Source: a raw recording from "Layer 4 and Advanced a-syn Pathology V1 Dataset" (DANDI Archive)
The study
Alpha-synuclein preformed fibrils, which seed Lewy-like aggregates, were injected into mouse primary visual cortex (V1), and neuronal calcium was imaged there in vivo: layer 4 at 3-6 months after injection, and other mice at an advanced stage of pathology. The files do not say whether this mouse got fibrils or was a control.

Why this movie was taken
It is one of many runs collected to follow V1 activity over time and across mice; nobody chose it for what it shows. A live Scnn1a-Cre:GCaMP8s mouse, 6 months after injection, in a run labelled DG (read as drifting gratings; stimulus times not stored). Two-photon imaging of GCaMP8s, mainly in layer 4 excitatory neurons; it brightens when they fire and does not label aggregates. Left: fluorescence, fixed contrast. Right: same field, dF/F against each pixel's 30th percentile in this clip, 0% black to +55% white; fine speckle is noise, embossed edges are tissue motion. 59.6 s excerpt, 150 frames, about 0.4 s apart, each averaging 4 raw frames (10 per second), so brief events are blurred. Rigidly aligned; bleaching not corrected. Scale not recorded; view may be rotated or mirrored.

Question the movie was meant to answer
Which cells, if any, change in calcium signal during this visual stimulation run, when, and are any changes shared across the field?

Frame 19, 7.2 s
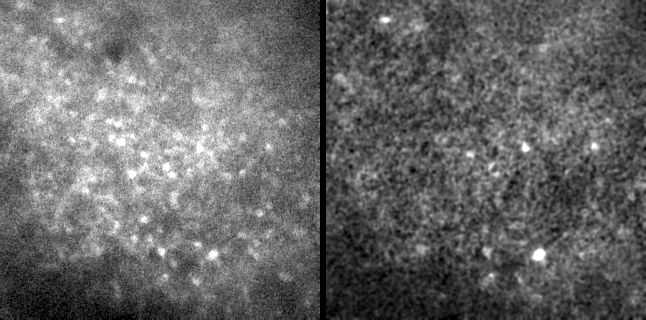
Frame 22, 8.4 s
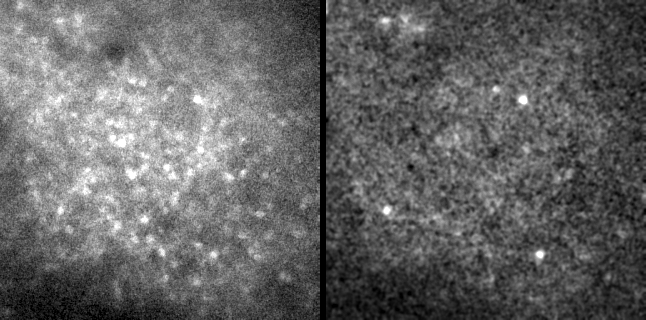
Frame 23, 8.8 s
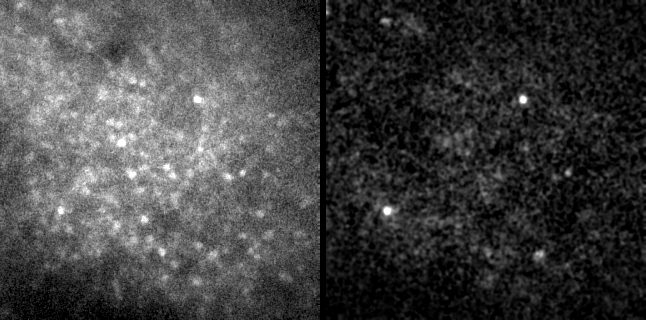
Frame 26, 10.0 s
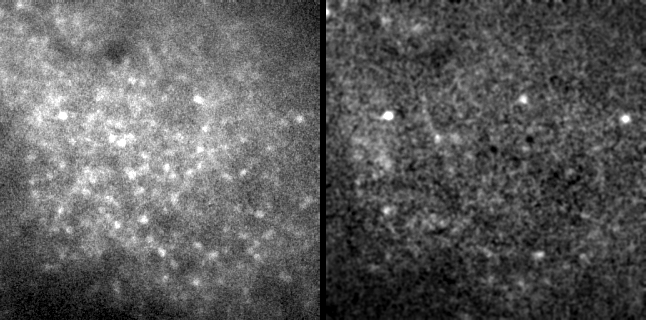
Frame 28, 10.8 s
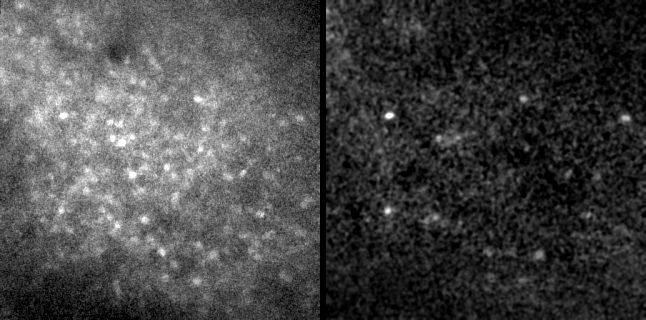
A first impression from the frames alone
Two neurons seem to switch from a low to a lastingly higher signal after first becoming active. Seen: in the dF/F close-ups a dark, below-surround spot recurs at one place at 7.2, 8.4, 11.6, 16.8, 18.4, 20.4 and 23.6 s. That place matches the upper cell of the close pair, which then fires at 25.6-26.0 s. A second dark spot, at 8.4 and 10.0 s, matches the central cell that appears at 34.4 s. Both sites later keep small positive traces even when the field is very low (central cell 37.6, 40.8, 54.4 and 57.6 s; pair cell 54.4-57.6 s), and the pair cell is more conspicuous in raw fluorescence after 26 s. My notes put the early dark spots down to jitter, but jitter should not keep choosing cells that brighten later. Inference: each cell's percentile baseline lies above its early level because its later level is raised. Sustained firing or raised resting calcium after a first burst could do this. The main rival is slow focal drift bringing these cells into the plane.

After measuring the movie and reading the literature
Two neuron sites stay brighter; cause undecided
In one minute of imaging of mouse visual cortex, two of 257 measured sites, picked because they looked unusual, become and stay somewhat brighter than their surroundings after about 25 seconds, but the whole image also changed at that moment, so a lasting switch in the cells cannot be told from bouts of activity and tissue movement.

The decisive tests for a lasting switch cannot be run here: there is no z-stack, no static colour channel, no stimulus or running record, and no later frames to look for a return.

What is seen is real but modest. Both places the reader named were dimmer than their surround in dF/F in at least 95% of frames before 25 s, and both stay brighter relative to the surround until the clip ends. They are two of 257 measured sites, picked because they stood out; they rank second and sixth for change in quiet level. Neither was dark in fluorescence. The raw signal of each changed by 5% or less to 40-51 s, while the surround dimmed by about 7-8%.

The upper cell of the pair rises abruptly at 25.6 s. Its most changed pixels go from 1.11 to 1.46 times the surround, fall to 1.18, then rise to 1.41 after 52 s. This looks like bouts of activity, and a local step remains after removing distant image changes (first of 257 sites). Against that simple reading, a wider area over the cell stays about 9% above its early level between bouts.

The central cell rises at the same moment, not at 34.4 s, and the spot at 37.6 s is chiefly another cell. Distant quiet pixels explain 86% of its trace and a step adds almost nothing. The same test found a clean 12% step in all 128 traces into which I put one, so it is not blind. Yet the distant components themselves look 90% like a step, and only this one site of 257 is fitted so well, which is odd if drift is the cause. I therefore leave drift and activity undecided.

The whole image also changed around 25-27 s, even away from the jumping cells (92nd-94th percentile of all times). Motion, a change of brain state, or weak shared activity could do that; which one is untested.

Averaging four raw frames cannot create a level lasting tens of seconds. The percentile display helps create the dark spots, and cutting a one-minute excerpt can make a long bout look lasting. By one rule, lasting upward steps occur in two of five other movies and downward ones in four of five.

The nearest paper opened describes sustained V1 responses during locomotion; axial motion artefacts are also known. What would be new is only the raised level in these sites, and its cause is unknown. Nothing links it to synuclein, since the injection group is not given.

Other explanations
1. Focal or non-rigid drift alone. For: coincident field-wide change, slow texture change, neighbour (93,179) also up about 5%. Against: the centre of the pair dip rises far more than its adjacent core; no sharpness jump, a linear shift/blur/contrast model explains only 3-5% of the difference images; epoch projections toward the other run's plane stay within about 0.03. About 8% for the pair, 35% for the central cell's lasting part.
2. Cell-intrinsic lasting switch or raised resting calcium. For: 2 of 2 sites stay raised for the 34 s left. Against: sites chosen after the fact; pair mostly falls back in its dip pixels; central trace lacks a clean step beyond drift; small raw change. About 10%.
3. Prolonged stimulus- or state-driven firing in a co-active group. For: (86,169), (76,188) and (169,151) lead the jumps at 25.6 s, with (26,214) tied third; pair-central correlation 0.72. Against: five ROIs jumping upward at that time is at the top of, but within, the 0-5 range at other times. Untestable without stimulus and running times. Likely contributor, about 50%.
4. Lateral jitter: about 0.3 px, reversing in seconds. About 3%.
5. Display and dimming: the percentile baseline mixes bright early and dim late frames and helps make dark spots; dividing by a dimming annulus inflates the late ratio. Contributes; does not explain the abrupt onset or why these ROIs exceed most of the 257.

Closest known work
Nearest opened: PMC11289260 (passages read): V1 neurons shift from transient to more sustained responses during locomotion. Same: sustained activity in mouse V1 during visual stimulation. Differs: behaviour known, responses on trial scale. Left as new: only a raised level lasting 34 s in two selected sites, cause unknown.
PMC7318612 (passages read): axial shifts of several microns change intensity in two-photon imaging; correction shown in awake mouse V1. Same: main rival. Differs: synaptic boutons.
PMC8643497 (passages read): somatosensory layer 2/3 hyperreactivity 9 months after striatal fibrils, transient kinetics unchanged. Differs: area, layer, indicator; its methods subtract slow baseline changes.
PMC11733020 (abstract only): aggregate-bearing motor cortex neurons hyperexcitable. Differs: region; no such switch in the abstract.
PMC11630621 (abstract only): plateau potentials and persistent firing in rat prefrontal slices. Differs: in vitro, other area.

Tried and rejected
In the first version I said drift accounts for the central cell and that the pair mostly returns; a check showed that the drift components themselves resemble a step (90%) and that the pair stays raised in the wider ROI, so both were narrowed. I also called the 25.6 s jump local; quiet pixels far from jumping cells change then too. Other attempts: early/late means; tile shifts; sharpness and linear motion model, no clear answer; other 6-month run as another plane (match 0.61; projections near zero); registration to the 4-month run, implausible shift. A first look placed the 10.0 s dark spot at (203,139); that site (z -5.2) and the central one (-3.2) are both dark then.

